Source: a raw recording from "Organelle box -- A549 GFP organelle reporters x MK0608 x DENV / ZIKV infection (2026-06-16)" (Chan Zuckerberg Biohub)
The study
Live A549 human lung adenocarcinoma cells carry a GFP organelle marker and an mCherry virus reporter. Wells are uninfected or infected with dengue or Zika virus, and receive MK-0608, an inhibitor of viral genome replication, or its solvent DMSO.

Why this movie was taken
It is one of nine fields of the uninfected, DMSO-treated well, the control for the drug and dengue wells with this marker. Nobody chose it for what it shows. Top left: GFP-G3BP1 (stress granule marker), maximum projection that may not span the cells' whole depth. Top right: label-free phase, one plane. Bottom left: mCherry pAL40, a dengue infection sensor; from general knowledge, such sensors are anchored in the endoplasmic reticulum and move to the nucleus when cut by viral protease. Bottom right: merge, GFP green, mCherry magenta. Spinning-disk confocal, 0.353 µm per pixel. Only four frames, at 0, 6, 12 and 18 h after the first, so cells can move, divide or detach unseen. Fluorescence is reduced in size, with fixed contrast and gamma 0.7; bright parts can saturate. Bleaching, drift and focus are uncorrected.

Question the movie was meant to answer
Without virus or drug, how are G3BP1 and the sensor distributed, and do they or the cells change over 18 h?

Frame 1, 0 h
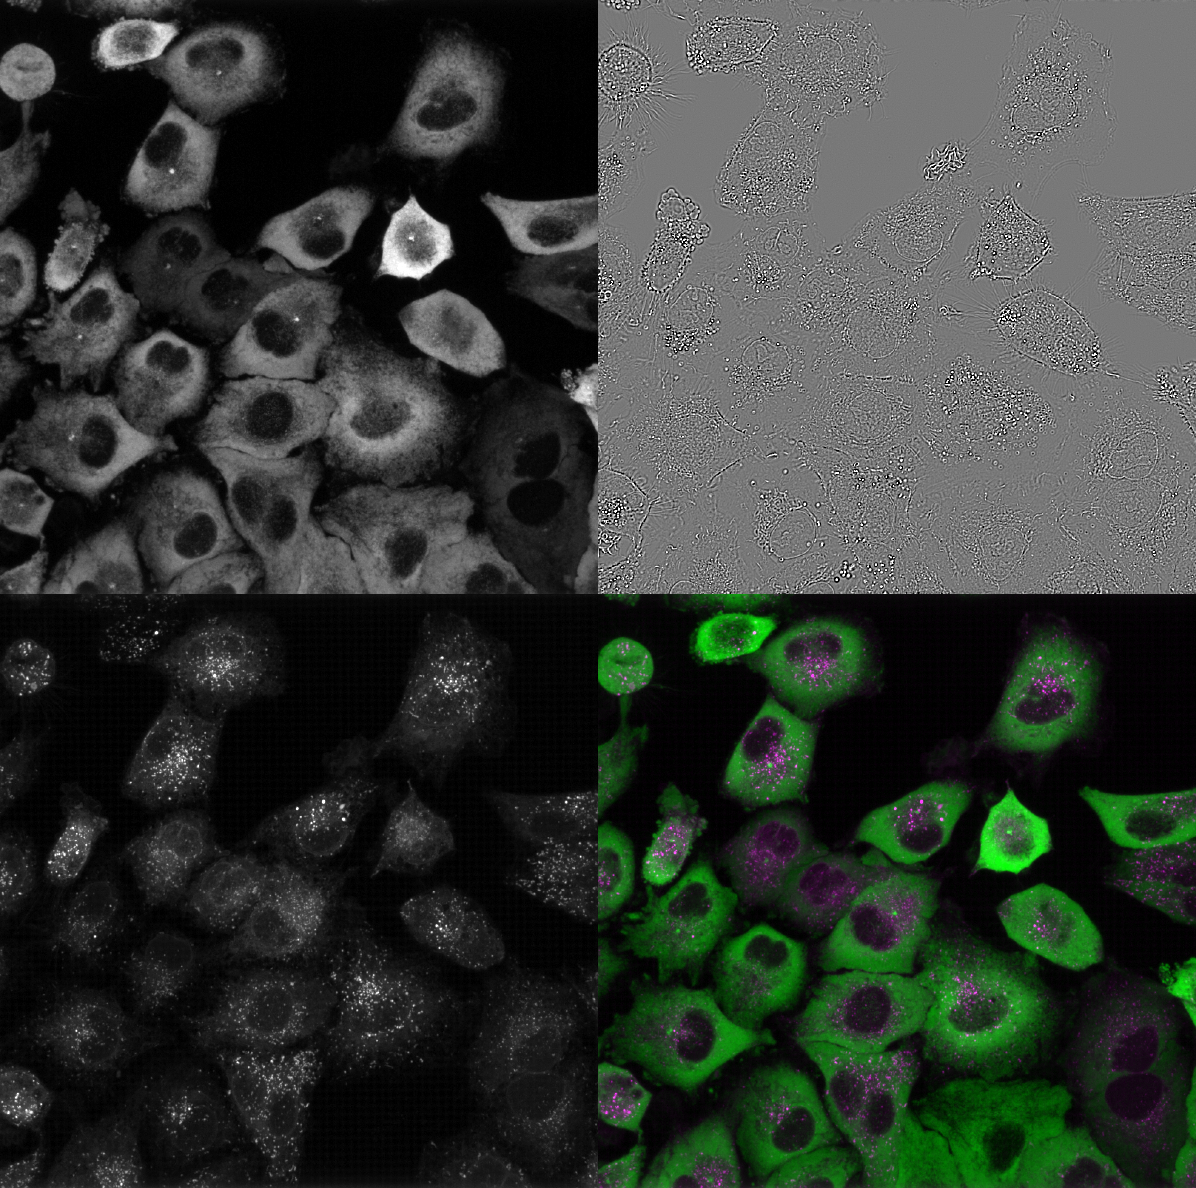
These A549 lung epithelial cells carry two cytoplasmic reporters. G3BP1 is an RNA-binding protein that normally stays dispersed; when stress stalls translation and releases mRNA from ribosomes, it condenses with that RNA into stress granules. The pAL40 sensor should stay tethered to ER membranes unless dengue protease cuts it and frees mCherry to enter the nucleus. With no virus and only solvent, this well tests whether either reporter, or the cells, change on their own over 18 h.

At the start, most cells look unstressed: G3BP1 fills the cytoplasm smoothly and is largely excluded from nuclei, and its level varies from cell to cell, probably through unequal expression. Several cells hold one compact G3BP1 focus, often beside the nucleus. Stress granules usually form as many scattered bodies, so this may be a centrosome-associated pool or an aggregate, but no marker here decides.

The sensor is not concentrated in nuclei, as expected without protease. A faint part outlines many nuclei, which fits tethering to the ER, since the nuclear envelope is continuous with it. Most of the bright signal sits in puncta clustered near the nucleus, probably lysosomes, where acid-resistant mCherry outlasts the protein it was fused to.

Cells form a loose, spread sheet covering about 60% of the field. One rounded cell held by retraction fibres has G3BP1 throughout, with no nuclear void and only a narrow pale bar across its middle; it is probably in mitosis, the bar being aligned chromosomes. An irregular, blebbed neighbour may be unhealthy.

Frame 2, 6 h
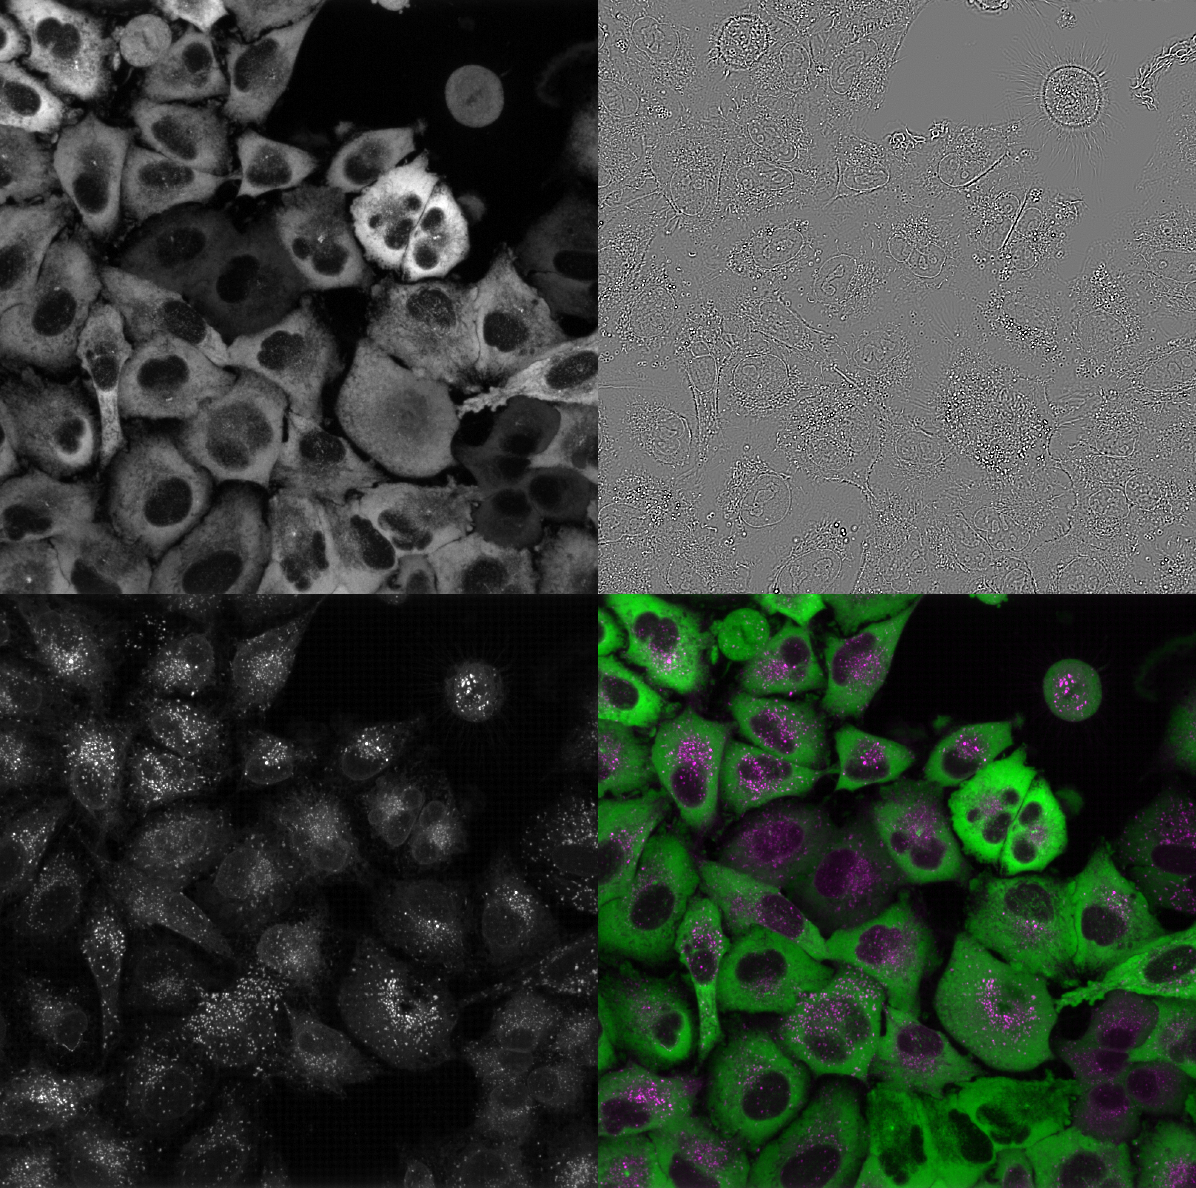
The uninfected cells have kept growing and dividing, and the sheet now covers about 77% of the field, although spreading and migration also contribute. Two round cells have G3BP1 throughout, with no nuclear void and a narrow pale bar near the middle: one stands in the open space on radiating retraction fibres, near where a spread cell sat at 0 h, and one is within the sheet. This fits mitosis, when nuclear envelope breakdown lets cytoplasmic proteins mix with nuclear contents, and the bar is probably aligned chromosomes. A large flat cell with only weak nuclear exclusion may be entering mitosis.

The very G3BP1-bright cell by the open space is gone; close to its place sit two equally bright cells pressed along a straight boundary, probably its daughters. Each has several nuclear profiles, individually outlined by the sensor, as expected of separate or deeply lobed nuclei left by faulty chromosome segregation, though no DNA marker confirms it.

In a G3BP1-poor patch that held two large nuclei, four compact cells now each hold one smaller nucleus, probably because both divided. The G3BP1 focus appears to be shared out with division: each bright daughter has its own.

G3BP1 remains smooth in other cells, so division and crowding have not triggered widespread stress granules. The sensor remains mostly in perinuclear puncta; faint haze over some nuclei was present earlier and is not evidence of cleavage.

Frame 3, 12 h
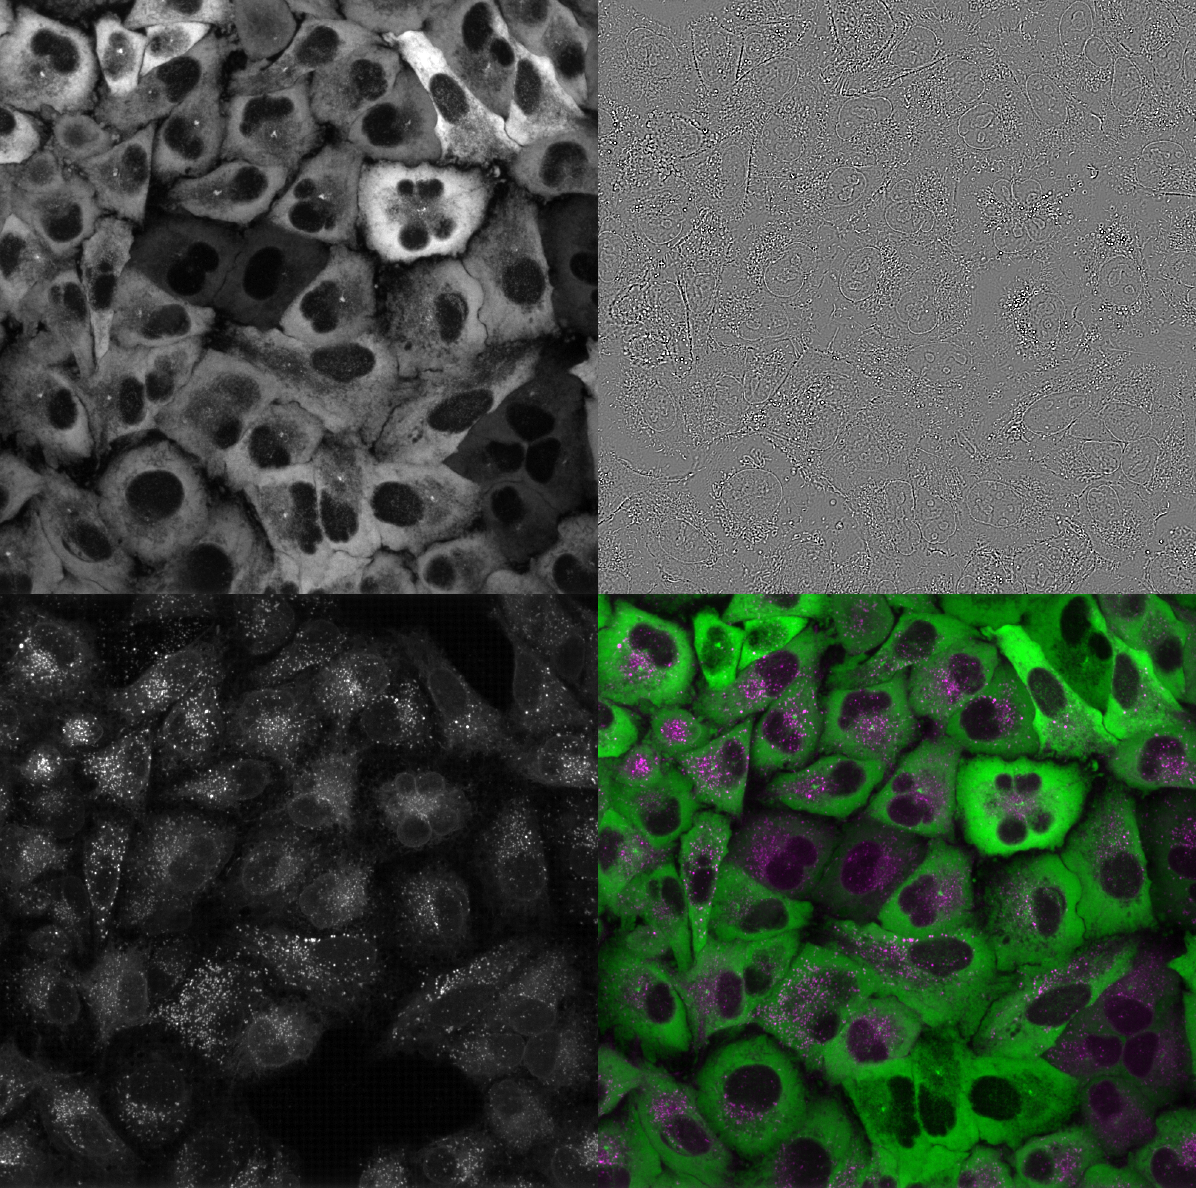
The uninfected cells have closed most of the open space into a nearly continuous sheet, now about 93% of the field, through spreading, division and probably immigration: strongly G3BP1-positive elongated cells now lie where it was bare. The round, probably mitotic cells are gone, and their daughters cannot be identified. A smooth-edged cell at the sheet's margin has G3BP1 across its nuclear region and may be the next to round up.

The two very G3BP1-bright cells now appear as one, with four or five nuclear profiles around a shared centre and no boundary between them. Cytokinesis probably failed, the furrow regressing before the final cut; fusion or unseen loss of one cell are alternatives. Such late failure is known in other epithelial cells, where trapped chromatin bridges made daughters merge 4.6 to 12 h after anaphase (PMC3343085). The earlier apparent division therefore probably did not complete.

Single G3BP1 foci remain about as common for the number of cells present, typically amid the perinuclear sensor puncta. Position alone cannot identify them: lysosomes gather around the centrosome, but mature stress granules also travel along microtubules to the perinuclear region (PMC3132543). One focus per cell fits a centrosome better. In the G3BP1-poor patch each of four nuclei has one focus beside it, and the merged bright cell holds several at its centre, as expected if foci follow centrosomes.

The sensor still shows no clear nuclear accumulation, and some G3BP1-positive cells have almost no sensor signal, so they could not report cleavage.

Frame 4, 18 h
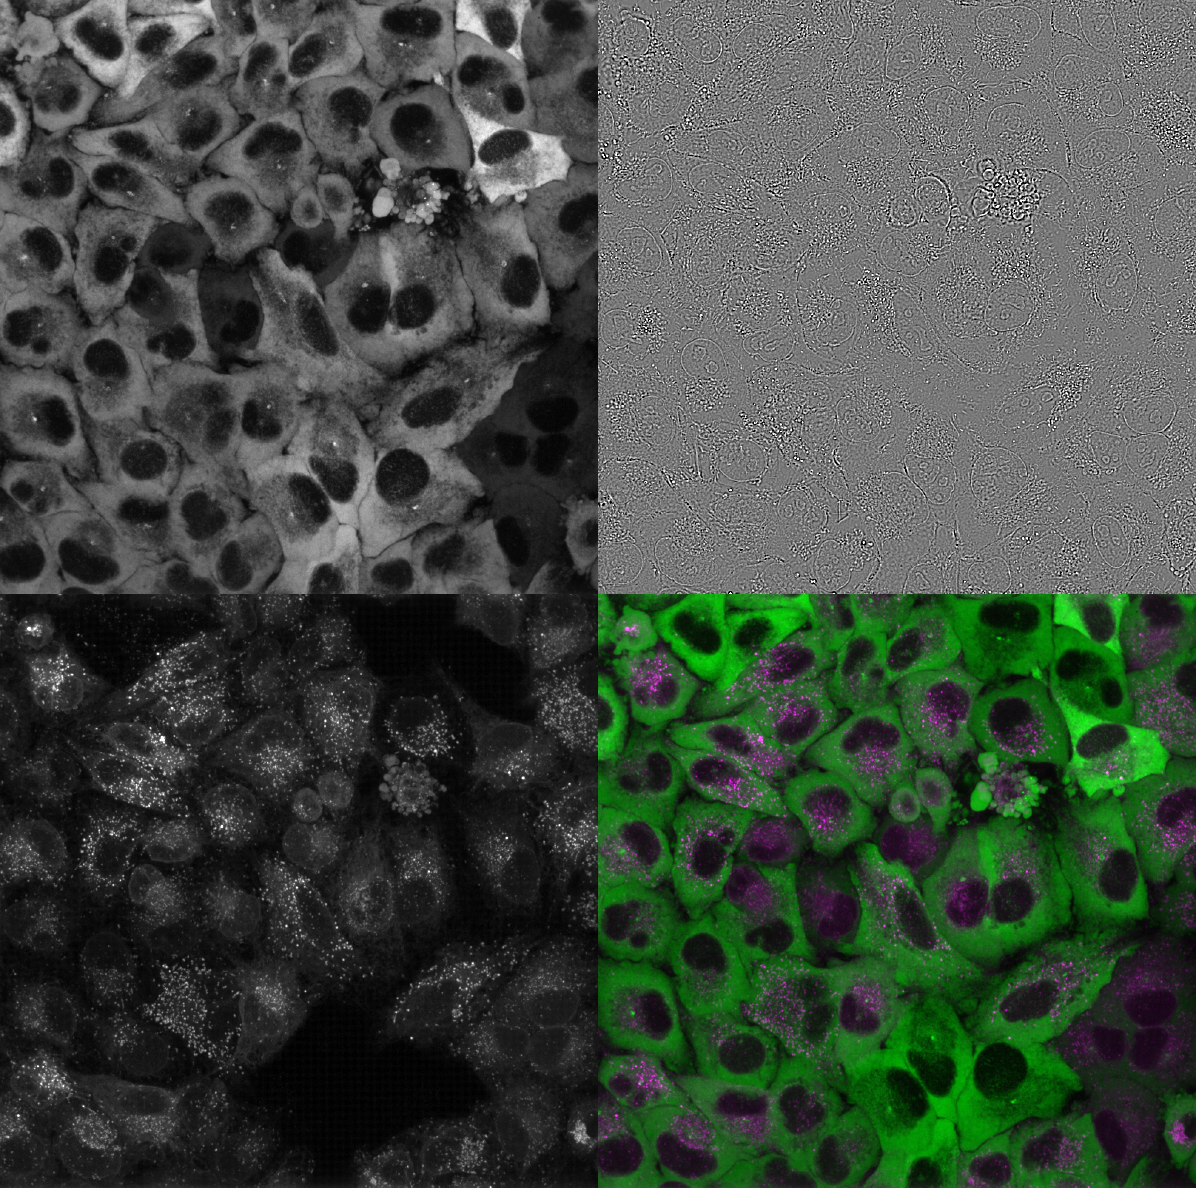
The very G3BP1-bright, multinucleate cell probably died: where it spread at 12 h there is now a shrunken body of clustered blebs, with fragments in a cleared gap. The sensor fills the blebs diffusely instead of sitting in puncta, so the corpse's inner organisation has probably collapsed. This fits apoptosis, in which actomyosin contraction drives blebbing, but without a caspase or membrane-integrity marker the death pathway stays open. Failed division may have contributed, as might high G3BP1 expression. Neighbours already cover part of the dead cell's former area, so the sheet seems to be closing over the loss.

The sheet still adds cells, although coverage has levelled off at about 94%, so cells are packing more tightly. Where two G3BP1-poor cells lay side by side, about four now sit, probably because daughters inherited the low expression. Two small, rounded cells near the corpse have regained nuclear exclusion of G3BP1 and are probably new daughters, though unhealthy cells are possible. In the other G3BP1-poor patch, three nuclei persist side by side without a clear boundary, but each keeps its own G3BP1 focus, so they may be three tightly joined cells and not one multinucleate cell.

Neighbours show no stress granule burst: G3BP1 remains smooth, with occasional single foci, and the sensor stays mostly punctate beside nuclei, without clear nuclear accumulation. Over 18 h, this control thus includes growth and sporadic death, but no widespread reporter response.

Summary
These uninfected A549 cells grew from a loose sheet covering about 60% of the field at 0 h to a nearly continuous one (93%) by 12 h through spreading, probable division and perhaps immigration, then packed more tightly. G3BP1 normally stays dispersed in the cytoplasm and condenses with untranslated mRNA under stress; here it remained smooth and mostly outside interphase nuclei throughout, with occasional single foci. Round cells with G3BP1 throughout, one at 0 h and two at 6 h, were probably mitotic, their open nuclear envelopes letting the protein mix. The dengue sensor should release mCherry into nuclei only when protease cuts it; it stayed mainly in perinuclear puncta, probably lysosomes retaining degradation-resistant mCherry, with a fainter haze and nuclear rim that fit its ER tether.

One very G3BP1-bright cell at 0 h was probably the parent of two cells, each with several nuclear profiles, seen at 6 h. These appeared as one multinucleate cell at 12 h, and a blebbed, fragmented corpse lay there at 18 h. Failed cytokinesis followed by apoptosis is a plausible account, not a proven one.

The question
The movie answers partly. All four frames show G3BP1 dispersed, without widespread stress granules, and the sensor's nuclear level unchanged. Both responses are detectable in this format: in a dengue-infected field of the same series, by 18 h nuclear sensor was about four times the level here, and several cells held many scattered G3BP1 foci. Thus neither solvent, crowding nor one nearby death (18 h) produced a sustained, widespread reporter response. The cells did change: the sheet filled between 0 and 12 h, and sporadic death occurred. Six-hour gaps could hide transient granules; after arsenite washout they disperse within about two hours (PMC3216988). Some cells barely express the sensor, and fields of one well are not replicates, so they cannot set a baseline or separate DMSO from untreated growth.

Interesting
1. G3BP1-positive cells nearly lacking sensor occupy one persistent patch from 0 h, with another evident at 12 and 18 h. Sensor-poor ground stays near 15% of the G3BP1-bright area, so these cells seem to grow in step with the rest. They may be clones with silenced or lost sensor. Moderate confidence; track lineages every 10 minutes, then measure sensor DNA and mRNA in sorted cells.

2. Single G3BP1 foci recur in all frames, often beside nuclei and amid sensor puncta. One G3BP1-poor patch goes from two nuclei to four, each of the four with its own focus by 12 h, and the merged bright cell has several at its centre. This favours a centrosome-associated pool over aggregates or small stress granules. Low to moderate confidence; stain for pericentrin and poly(A) RNA, test cycloheximide, which promotes stress granule disassembly (PMC3132543), and check endogenous G3BP1.

3. The brightest G3BP1 cell became multinucleate and probably died. High G3BP1 might worsen survival after failed division, but one cell cannot show this, and the three adjoining G3BP1-poor nuclei at 12 and 18 h are not a sound comparison, since they may belong to separate cells. Low confidence; induce cytokinesis failure across a range of G3BP1 expression, imaging DNA, membrane and caspase reporters.

